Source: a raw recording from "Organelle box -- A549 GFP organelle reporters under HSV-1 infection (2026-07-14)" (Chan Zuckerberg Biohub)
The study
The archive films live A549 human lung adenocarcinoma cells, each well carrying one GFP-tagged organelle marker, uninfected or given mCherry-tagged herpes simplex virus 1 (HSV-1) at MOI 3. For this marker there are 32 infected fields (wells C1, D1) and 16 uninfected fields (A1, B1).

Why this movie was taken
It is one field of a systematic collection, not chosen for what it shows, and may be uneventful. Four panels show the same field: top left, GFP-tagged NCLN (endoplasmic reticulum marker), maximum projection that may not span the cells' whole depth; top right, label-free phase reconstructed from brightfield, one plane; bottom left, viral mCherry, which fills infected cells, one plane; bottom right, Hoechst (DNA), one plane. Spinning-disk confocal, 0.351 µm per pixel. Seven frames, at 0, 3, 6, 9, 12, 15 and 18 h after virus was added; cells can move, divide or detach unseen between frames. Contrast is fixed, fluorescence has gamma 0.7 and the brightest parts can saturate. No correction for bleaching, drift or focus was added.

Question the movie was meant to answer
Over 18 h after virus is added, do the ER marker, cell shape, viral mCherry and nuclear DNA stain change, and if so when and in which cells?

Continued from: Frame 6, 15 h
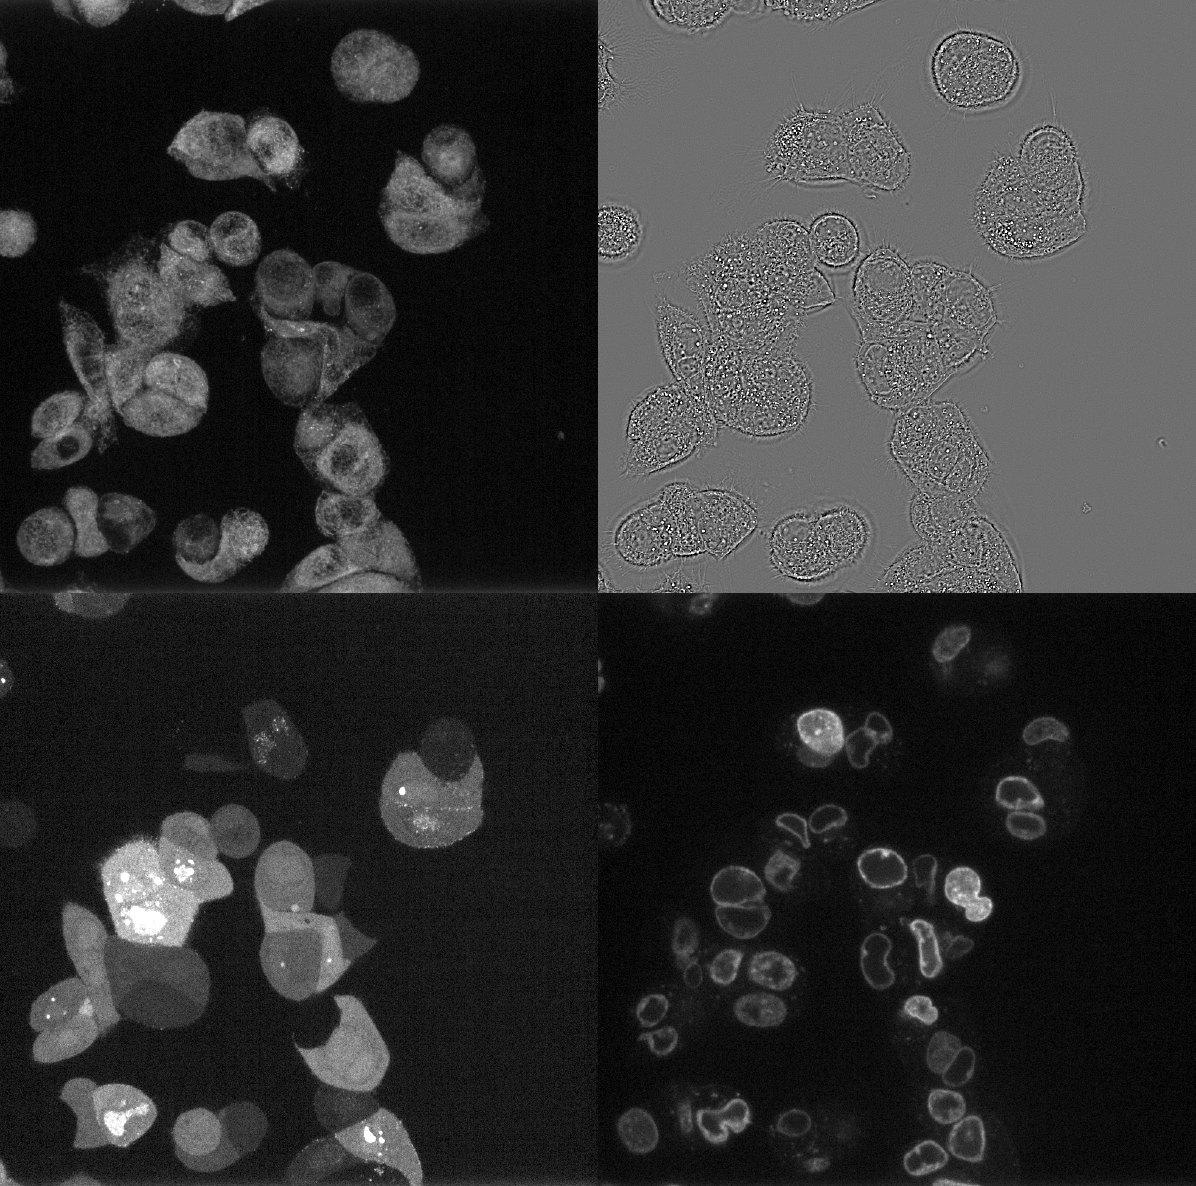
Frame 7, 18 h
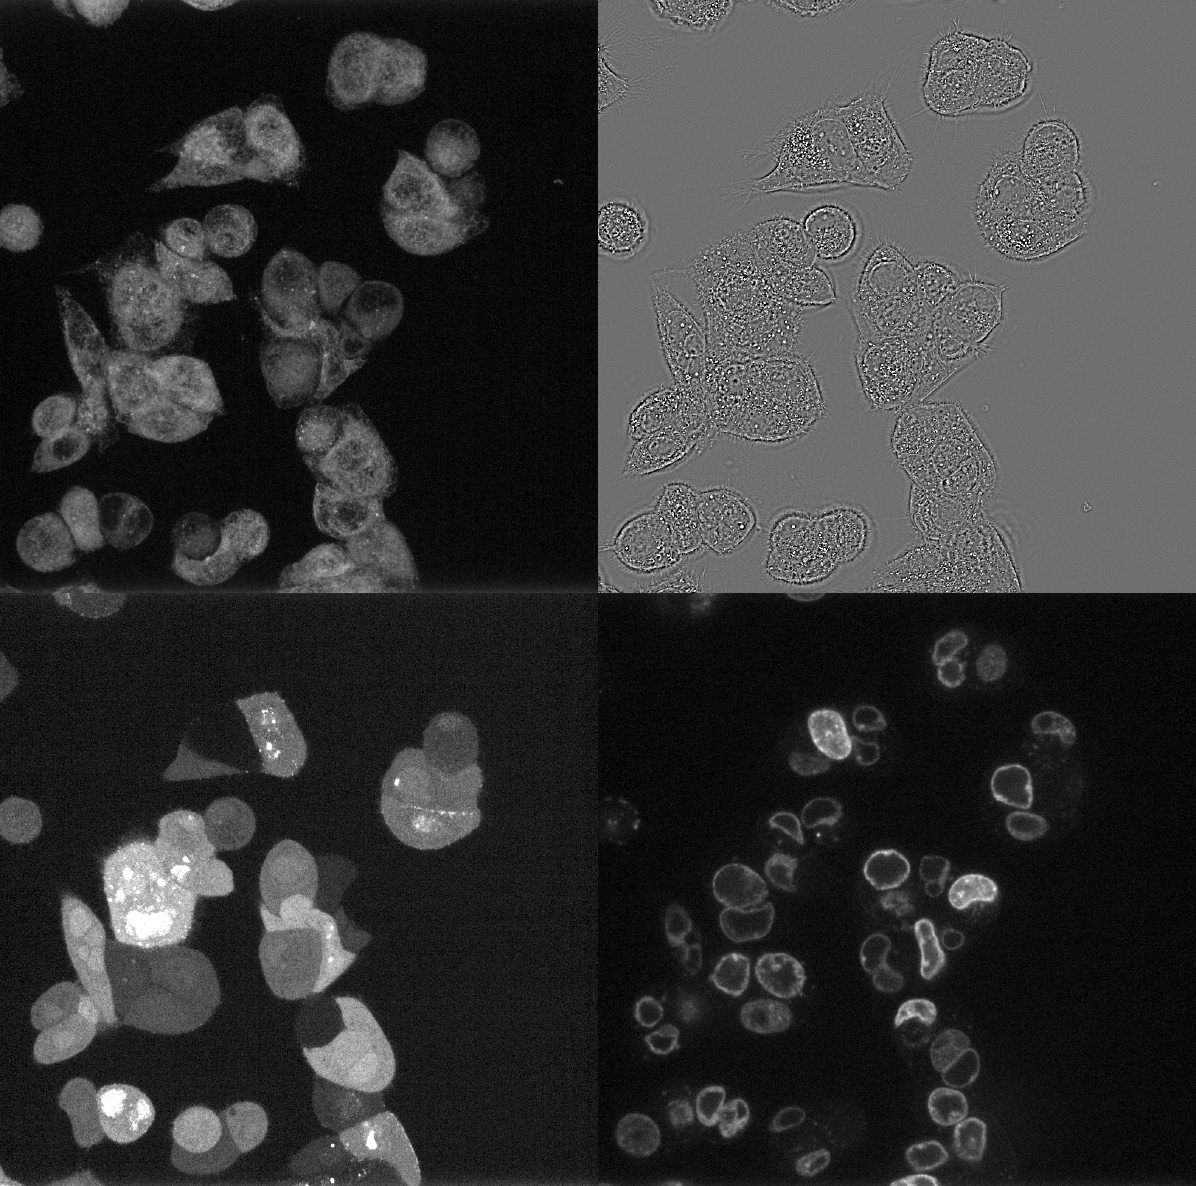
Infection is mostly deepening in cells already positive, with a few last cells, such as the small round one in the lower chain, just becoming detectable. In the upper pair, one cell's nuclear speckles have merged into larger, brighter mCherry foci and puncta now dot its edge, repeating the sequence seen in the left cluster, probably as replication compartments grow and particles leave. Its neighbour remains negative with a filled nucleus, while the faintly positive third cell spreads farther from beneath it, so early infection does not force rounding.

In the right-hand group, the straight row of puncta has brightened between two NCLN-GFP bodies. mCherry is now nearly equal on both sides, which a syncytium would also give, but both cells brightened rather than one diluting into the other and the NCLN boundary persists. This modestly favours virions gathering at a junction, a route used in HSV-1 cell-to-cell spread (PMC8704881).

The top round mass, two bodies at 12 h that overlapped at 15 h, again shows two and stays at mCherry background. It contains Hoechst-rimmed nuclear profiles, so rims alone do not prove infection. A round lower-left cell is also negative and keeps a filled nucleus. NCLN-GFP still leaves the bright cluster's nuclei poorly outlined, as at 15 h; ER disturbance and ER overlying nuclei in projection both remain possible.

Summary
HSV-1 uses the host nucleus to copy its genome and assemble capsids, and the ER and nuclear envelope to make glycoproteins and release capsids. At 0 h the A549 cells formed a mostly flat island with NCLN-GFP spread through the cytoplasm and no detectable viral mCherry. Retraction was visible by 3 h and split the island by 6–9 h, leaving compact clusters; ER-covered area fell from 54% to 26% of the field. In three uninfected fields it grew instead, so loss of spread goes with virus exposure.

mCherry was barely above background in parts of the island at 3 h and clear in a few cells at 6 h. By 9 h the left cluster had bright nuclear foci in Hoechst-poor nuclei, consistent with replication or capsid-assembly sites. Expression reached many more cells by 12–15 h, and by 18 h most remaining cells were positive. Puncta at cell edges, from 12 h, probably mark particles leaving. Many nuclei became hollow and Hoechst-rimmed, as expected when viral compartments displace chromatin. The ER compacted with its cells. Staggered onset could reflect unequal genome delivery, events within the nucleus or secondary infection; this movie cannot separate them.

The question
Largely answered. mCherry clearly rises: traces at 3 h, a minority at 6 h, nuclear foci at 9 h, and most cells by 15–18 h. Nuclear DNA changes too: rims and hollow interiors spread from 6–9 h to over half of nuclei by 15–18 h, mostly in positive cells, but remain rare in two uninfected fields. Cell shape changes earliest, from 3 h. Rounding includes negative cells while some positive cells stay spread, so exposure is linked to rounding but the cause within each cell is not shown. NCLN-GFP follows cell compaction and covers many nuclei from 9 h, unlike uninfected fields, probably largely because rounded cells stack ER over nuclei. It dims from 3–6 h, by about 40% over 18 h against 17–27% in uninfected fields, so bleaching may explain only part; focus, projection and cell loss prevent assigning the rest to virus. No clear ER collapse is seen.

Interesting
1. Two cells, in the upper pair and right of the central cluster, keep bright, filled nuclei and stay mCherry-negative to 18 h beside positive neighbours; a round lower-left cell is also negative with a filled nucleus. They may have escaped infection or silenced viral genomes; abortive infection is known in other cells (PMC6570482). Negativity in the imaged plane is fairly certain, resistance is not. Genome FISH, ICP4 staining and cell-cycle markers would distinguish these.

2. mCherry puncta line the boundary between two right-hand cells at 15 h and brighten at 18 h, while mCherry becomes nearly equal on both sides. Virions may be gathering at an intact junction for cell-to-cell spread, or the cells may be fusing. Confidence is high for the alignment, low for virions. Test with capsid, glycoprotein, membrane and junction staining and electron microscopy.

3. The central spindle cell has a hollow nucleus from 9 h, yet its mCherry stays mostly diffuse to 18 h, whereas the left cluster had large foci by 9 h. Infection may stall before capsid assembly, or one plane may miss foci. Confidence is low. Z-stacks with ICP8 and capsid staining, imaged more often, would test this.

